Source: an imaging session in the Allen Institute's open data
# A motor cortex neuron that earned water with bursts it already had

A thirsty mouse was given control of a water spout through one neuron in its motor cortex. It won 77 of 115 trials, which looks like a newly learned skill. Yet the neuron had been bursting more often before that day's task began, with the mouse at rest, and that resting activity would have moved the spout at least as well.

The bursts were also shared. They belonged to a group of cells that was already acting together at rest. Over 22 minutes of reward, the chosen neuron never pulled away from that group. What changed was timing, and in an unexpected direction: early bursts dropped out, so that the cells often stayed quiet while the spout crept halfway in and then finished the job. When the water came, the cells parted ways. Four held a high plateau through drinking and one fell silent for a second.

## The circuit and the task

Layer 2/3 of motor cortex is a sheet of interconnected neurons that combines input from sensory cortex, frontal cortex and thalamus, and drives the deeper cells that carry commands out of the cortex. A brain-computer interface asks how finely an animal can steer this network. The experimenter makes reward depend on one cell, the conditioned neuron, and the brain must find some way to activate it.

In published work on this task, mice improved within tens of trials. The conditioned neuron's response grew about 2.2-fold by trial 40 while most surrounding cells changed little, and local connections changed too (Daie and colleagues, 2026, bioRxiv preprint).

Here, a two-photon microscope followed 22 hand-picked cells, 150 µm deep in the primary motor cortex of a 15-week-old male. Their fluorescence, taken to report calcium and therefore firing, was measured 58 times a second. The mouse carried the gene-editing enzyme Cas9, but the records name no gene edit, cell type or training history. Below, "neighbours" means the other 21 cells in the field.

After 104 seconds of rest, the task began. Each trial opened with a tone. Whenever the conditioned neuron was brighter than a fixed threshold, the spout advanced, faster for a brighter signal and usually within about 40 ms. If it covered 7 mm within 10 seconds, a lick released water. After a reward, the next trial waited at least three seconds, and until the neuron was briefly quiet. The threshold never changed.

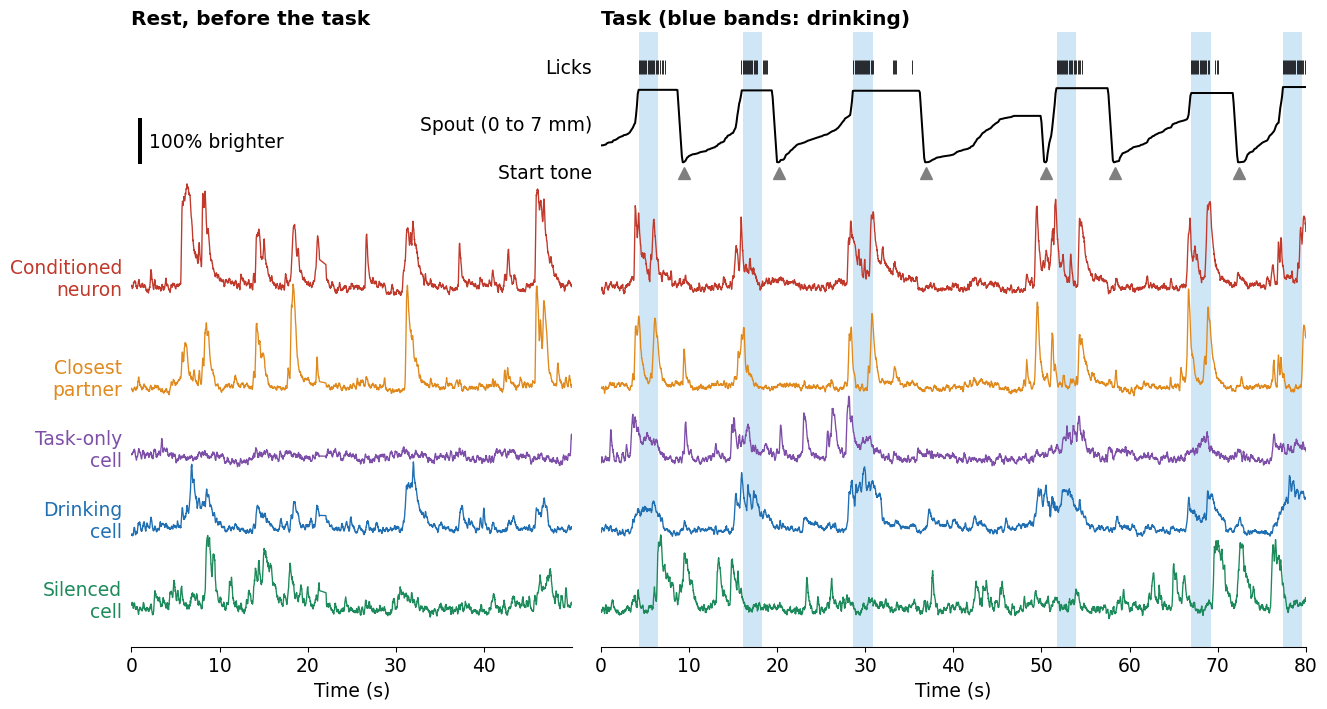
The traces show five cells at rest and during the task. The conditioned neuron is mostly quiet, with abrupt bursts, counted here when it rose at least 70% above its resting brightness; rises less than a second apart count as one. It made 109 in the task, with a median peak of 171%. The spout creeps, then lunges when a burst arrives. Bursts occurred in 76 of the 77 successful trials and in 8 of the 38 failures. Water followed the start of a burst by a median of 0.9 seconds.

## 1. The rewarded burst was a group event that predated the task

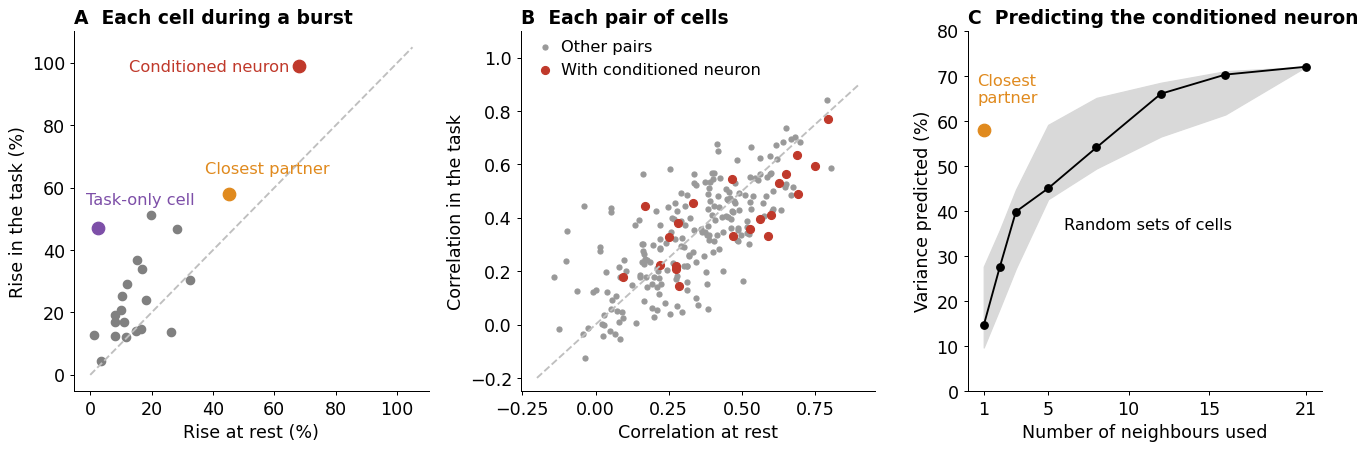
When the conditioned neuron burst during a trial, 20 of its 21 neighbours brightened well beyond what randomly shifted times produced. Eight rose strongly, by 29–58%, against 99% in the conditioned neuron itself over the first 0.6 seconds (panel A). Resting bursts were weaker: the average neighbour rose by 15%, against 23% in trials. A single shared fluctuation accounted for 39% of the population's variance, both at rest and in the task.

The detailed partnerships carried over as well. The average correlation between two cells was 0.34 in both periods, and pairs that were tightly coupled at rest stayed so in the task (panel B). Across 231 pairs, the two patterns matched with a correlation of 0.73; scrambling the cells' identities almost never gave more than 0.30. One cell, the closest partner, tracked the conditioned neuron with a correlation of 0.79 at rest and 0.77 in the task, with no measurable lead or lag. It was a separate cell: its frame-to-frame noise was nearly independent, and it sat out 13 of the 109 bursts.

Drinking was not needed to recruit the group. Nearly the same pattern appeared in 18 task bursts with no water or spout contact. Some of the shared signal is surely glow from surrounding axons and dendrites, which could supply much of the rise in the half of the neighbours that gained less than 20%. But after allowing for that common signal and for image motion, the closest partner's correlation was still 0.71.

The likely mechanism is a common input, perhaps amplified by local excitatory connections. Movement-related activity is known to be widespread in the mouse brain (Wang and colleagues, 2025, Nature Neuroscience), and a reasonable guess is that each burst accompanied a shift of the paws, face or posture. The brain did move slightly more during bursts without licking than in quiet periods, by 2.9 against 2.2 µm. Body movement itself was not measured here.

## 2. A few neighbours carried most of the control signal

The 21 neighbours together predicted 72% of the conditioned neuron's variance in held-out stretches of the task (panel C). The closest partner alone predicted 58%, and the other 20 without it predicted 62%. One random neighbour typically gave 15%, five gave 45% and twelve gave 66%. Image motion alone gave 4%, and time-shifted neighbours gave nothing.

The relationships present at rest, carried over unchanged, still predicted 54%. If reward had singled out the conditioned neuron, its bursts should have increasingly exceeded that prediction. They showed no such trend (rank correlation with time, −0.02).

This redundancy probably reflects the shared drive, and it matters for learning. Water was tied to one cell, but almost every reward also followed activity in many others. Repeating the whole group event was enough, so the circuit had little reason to discover which member counted.

## 3. One cell joined the group only when the task was on

The group's membership was not completely fixed. One neighbour ignored the resting bursts, rising by only 3%, yet rose by 47% during bursts within trials. Its correlation with the conditioned neuron went from 0.17 to 0.44. It also joined task bursts that earned nothing, rising by 43%, so it was not simply responding to water.

This cell was nearly silent at rest, with one burst of its own, but burst five times a minute in the task, often without the conditioned neuron. It was active from the first trial and did not strengthen afterwards. Most cells brightened briefly at the start of a trial, and this one was among the strongest, with a 19% rise peaking 0.14 seconds after the tone.

Such an immediate change suggests gating by context. An input related to alertness or to expecting water could hold the cell near its firing threshold, letting the group's drive through. This is a guess based on one cell and 20 resting bursts, and a small change in how that cell was sampled between the two recordings cannot be excluded.

## 4. Reward did not make the neuron burst more

The conditioned neuron burst 11.5 times a minute at rest and 4.9 times a minute in the task, or 5.6 counting only the time when it could move the spout. No task stretch as long as the rest period held more than 13 bursts, against 20 at rest. The partner's rate roughly halved too. The lost events were the smaller ones: bursts above 150% came about three times a minute in both periods.

Replaying the recorded signal through the spout's control rule reproduces the outcome of 112 of the 115 real trials. The resting activity, replayed in the same way and scaled to the task's average resting brightness, would have succeeded in 94% of ten-second windows, though in nearer 80% of those that began between bursts, as most trials did. The mouse achieved 67%. The rest period holds only about ten independent windows, so the safe conclusion is that resting activity was already sufficient.

Nor did performance climb. The mouse won 82% of trials 1–28 and 80% of trials 51–100. Activity in the second before water showed no significant growth in any of the 22 cells. The conditioned neuron's median burst peak did grow from 143% to 184% between those two blocks, but the peak it reached before each reward showed no trend over the session (rank correlation 0.01). Bursts within trials meanwhile fell from 8.2 to 6.1 a minute.

The probable explanation is that the task demanded nothing new. In the published experiments, conditioned neurons were chosen so that reliable reward required a change in activity. This cell paid off from the first trial. The mouse had been on restricted water for four weeks, so the bursts may have been shaped in earlier sessions. The higher rate at rest may reflect a mouse still fidgeting, or a neuron picked because it happened to be busy.

## 5. Early bursts dropped out, leaving a quiet interval

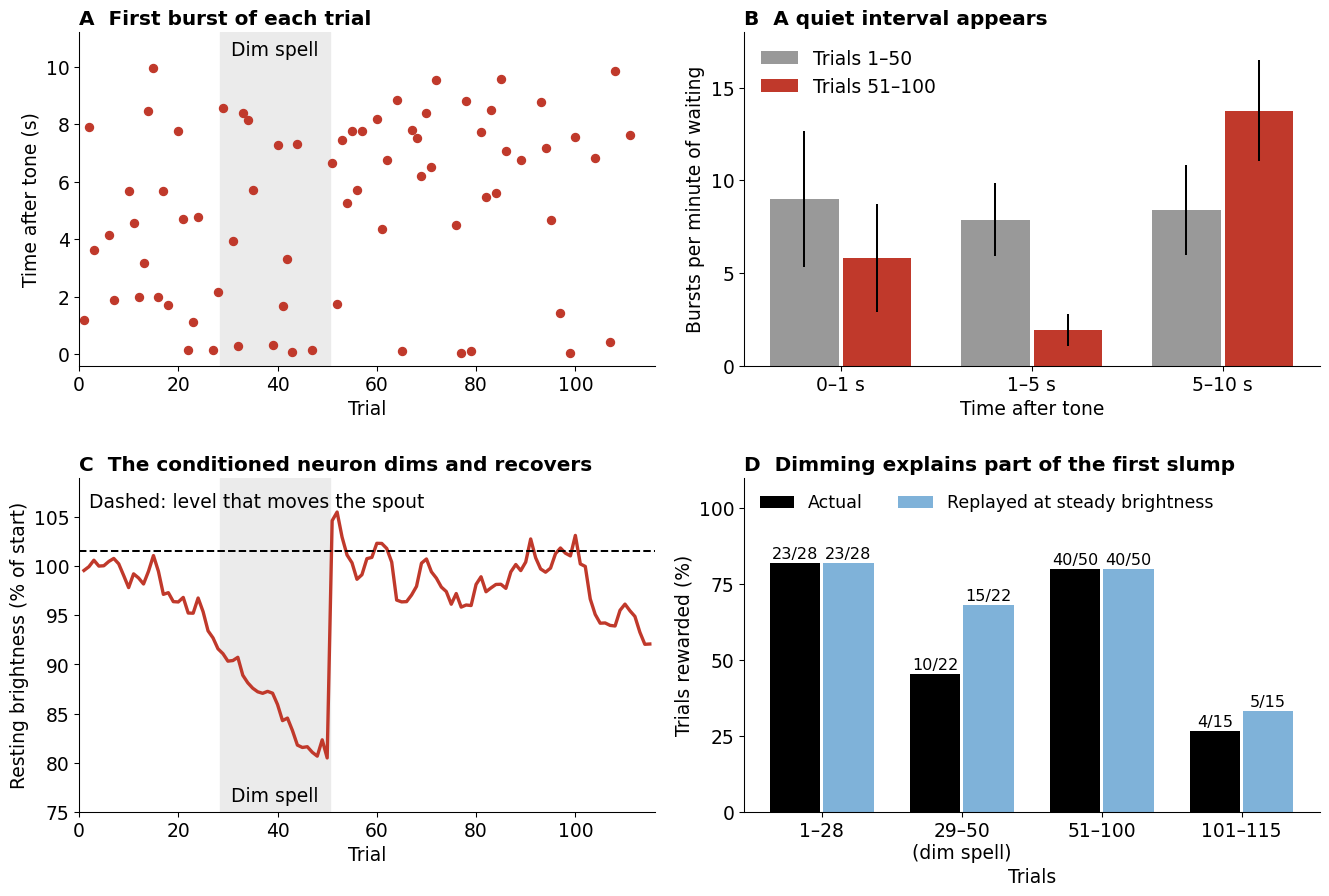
In trials 1–50, a burst was about equally likely at any moment of waiting: 7.9 per minute between one and five seconds after the tone, and 8.4 per minute after that. In trials 51–100, those rates were 1.9 and 13.8 (panels A and B). The fourfold loss of early bursts was the clear change; the gain in late ones could be chance. The median delay to the first burst lengthened from 3.8 to 6.8 seconds, leaving aside trials that opened in mid-burst. A few bursts continued to come right at the tone.

Shuffling the trial order rarely produced so large a change (p = 0.016, allowing for the dividing trial having been chosen after the fact). The evidence is weaker when only bursts above 100% are counted (p = 0.15). The combined activity of seven strongly participating neighbours shifted in the same direction. The quiet interval appeared after failures as well as successes, although failures were few, which argues against a simple pause after drinking.

By the time the late bursts began, the spout had typically crept 3.8 of its 7 mm. One reading is that the circuit had come to wait for the approaching spout, and that a burst was the start of the mouse's move to meet it.

Time and distance grew together, but the evidence leans towards time. In trials 29–100, elapsed time predicted bursts beyond the spout's position a second earlier, while position added nothing reliable to time. An internal estimate of time, or declining urgency as thirst eased, would fit. Whatever the cause, waiting did not speed up reward: the median successful trial took 4.5 seconds in trials 1–28 and 7.1 seconds in trials 51–100.

## 6. A slump and recovery came partly from the optics

The creep had a mundane source. The threshold lay only about 1% above the conditioned neuron's initial resting brightness, while single images fluctuated by about 12%. Upward fluctuations advanced the spout and downward ones did not pull it back. It therefore crept at about 0.5 mm a second, and 44% of all its travel happened outside bursts.

This made success sensitive to brightness. Over the first nine minutes the conditioned neuron dimmed by 19% (panel C), and five other cells dimmed by 16–38%. Then all six recovered abruptly, the most affected within about a tenth of a second, while the other 16 changed by 7% or less. A lasting step of that kind is almost certainly optical, perhaps a bubble clearing from the light path.

During the dim spell, trials 29–50, the creep slowed to 0.18 mm a second and the mouse won only 10 of 22 trials, where its usual rate would have given 18. The same activity replayed at steady brightness would have won 15 (panel D). The other seven trials held no burst, in the conditioned neuron or its undimmed partner, and creep alone almost never earned water. After the recovery the mouse won seven in a row. Judged by behaviour alone, this would have passed for forgetting and relearning. The episode may also have influenced burst timing, since the quiet interval was first evident during it.

The final slump, 4 wins in 15 trials, was mainly neural. Brightness sagged again, but restoring it would have added only about one win, because bursts had fallen to 1.9 a minute within trials. Drinking bouts had been shortening, so satiety is a likely contributor.

## 7. At the water, the cells parted ways

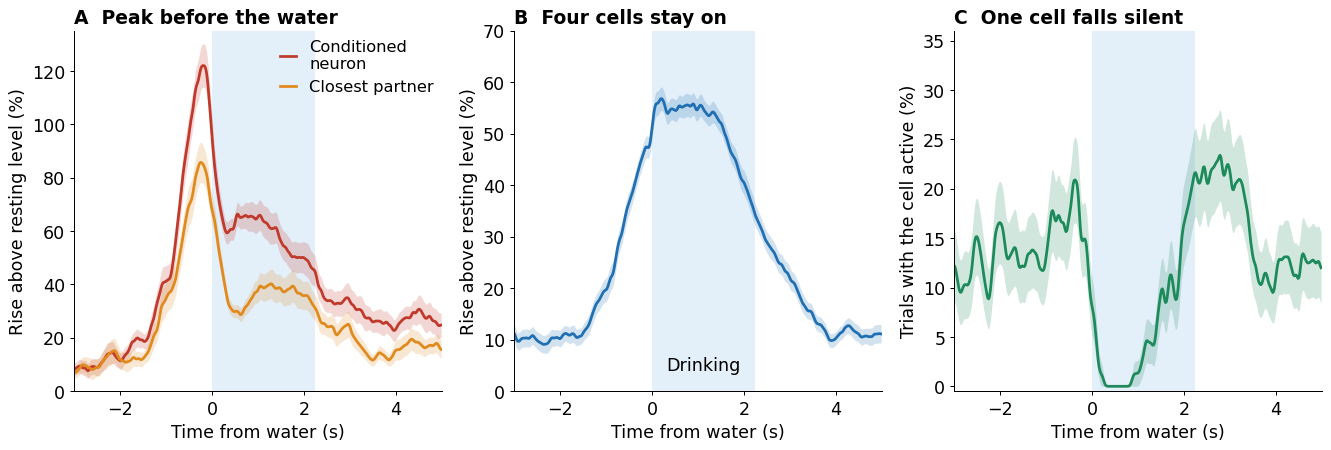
The conditioned neuron and its partner peaked about 0.2 seconds before the water and lost half or more of that signal by 0.35 seconds after it (panel A). The first cell's peak is built into the task; its partner's is not. Both stayed partly active while the mouse drank, licking 7.7 times a second for a median of 2.2 seconds.

About half of the cells stayed brighter after rewarded bursts than after unrewarded ones. Four stood out by rising with the burst and then holding a high level through drinking (panel B). Two seconds after a rewarded burst began, they were still 44% above their earlier level. At the same point after an unrewarded burst they were less than 10% above it, and after resting bursts they had returned to baseline. The plateau therefore depended on drinking or reward, and was not just slowly fading fluorescence. These cells correlated with one another at 0.56–0.84. Only two of the four clearly stayed on longer in longer bouts, so they may not all be simple followers of the tongue.

Very few cells were needed to tell whether the mouse was licking. On a scale where 0.5 is chance and 1 is perfect, the best single cell scored 0.91, five random cells typically scored 0.91, and all 22 scored 0.94. Image motion alone scored 0.76, but the cells still reached 0.92 once it was discounted.

The simplest mechanism is two overlapping inputs: a brief one that launches the group burst, and a sustained one tied to mouth movement, posture or the water itself. Because licking and water nearly always came together, their contributions cannot be separated.

## 8. The start of drinking silenced one cell

One neighbour was active, meaning more than 40% above its resting brightness, for 12% of the task and 24% of the rest period. Between 0.3 and 1.1 seconds after water, it was active only 0.4% of the time (panel C). Across all 77 rewards it began just one event in the first second, where at least ten were expected by chance (p < 0.001). It then resumed while the mouse was still licking, and was active for 9% of the remaining drinking time.

This cell was not opposed to the group burst itself. It rose with resting bursts, and was 31% brighter two seconds after unrewarded ones. It went quiet specifically when the mouse started to drink, while most of the field was bright, so background glow cannot explain the silence. A brief wave of local inhibition at the water's arrival is one plausible mechanism. Another is that the cell follows a movement that pauses as drinking starts.

A second cell also dipped at the water, but that dip is doubtful. The plane of focus oscillated about every six seconds throughout the session, apparently because the automatic focus kept overshooting, and it also shifted during drinking. Measured motion accounted for 35% of the second cell's variance, against 5% for the silenced cell, 8% for the conditioned neuron and 15% for the median cell.

## What this session adds

In this one mouse, control of a device by a single neuron rested on an existing group event. One more cell joined it during the task, its timing shifted over minutes, and drinking determined which cells continued afterwards. The 22 cells were picked by hand, so their proportions need not describe layer 2/3 as a whole. The session does not contradict the selective learning seen elsewhere. It suggests that when a shared burst already earns the reward, the cortex can go on using it without singling out the chosen neuron.

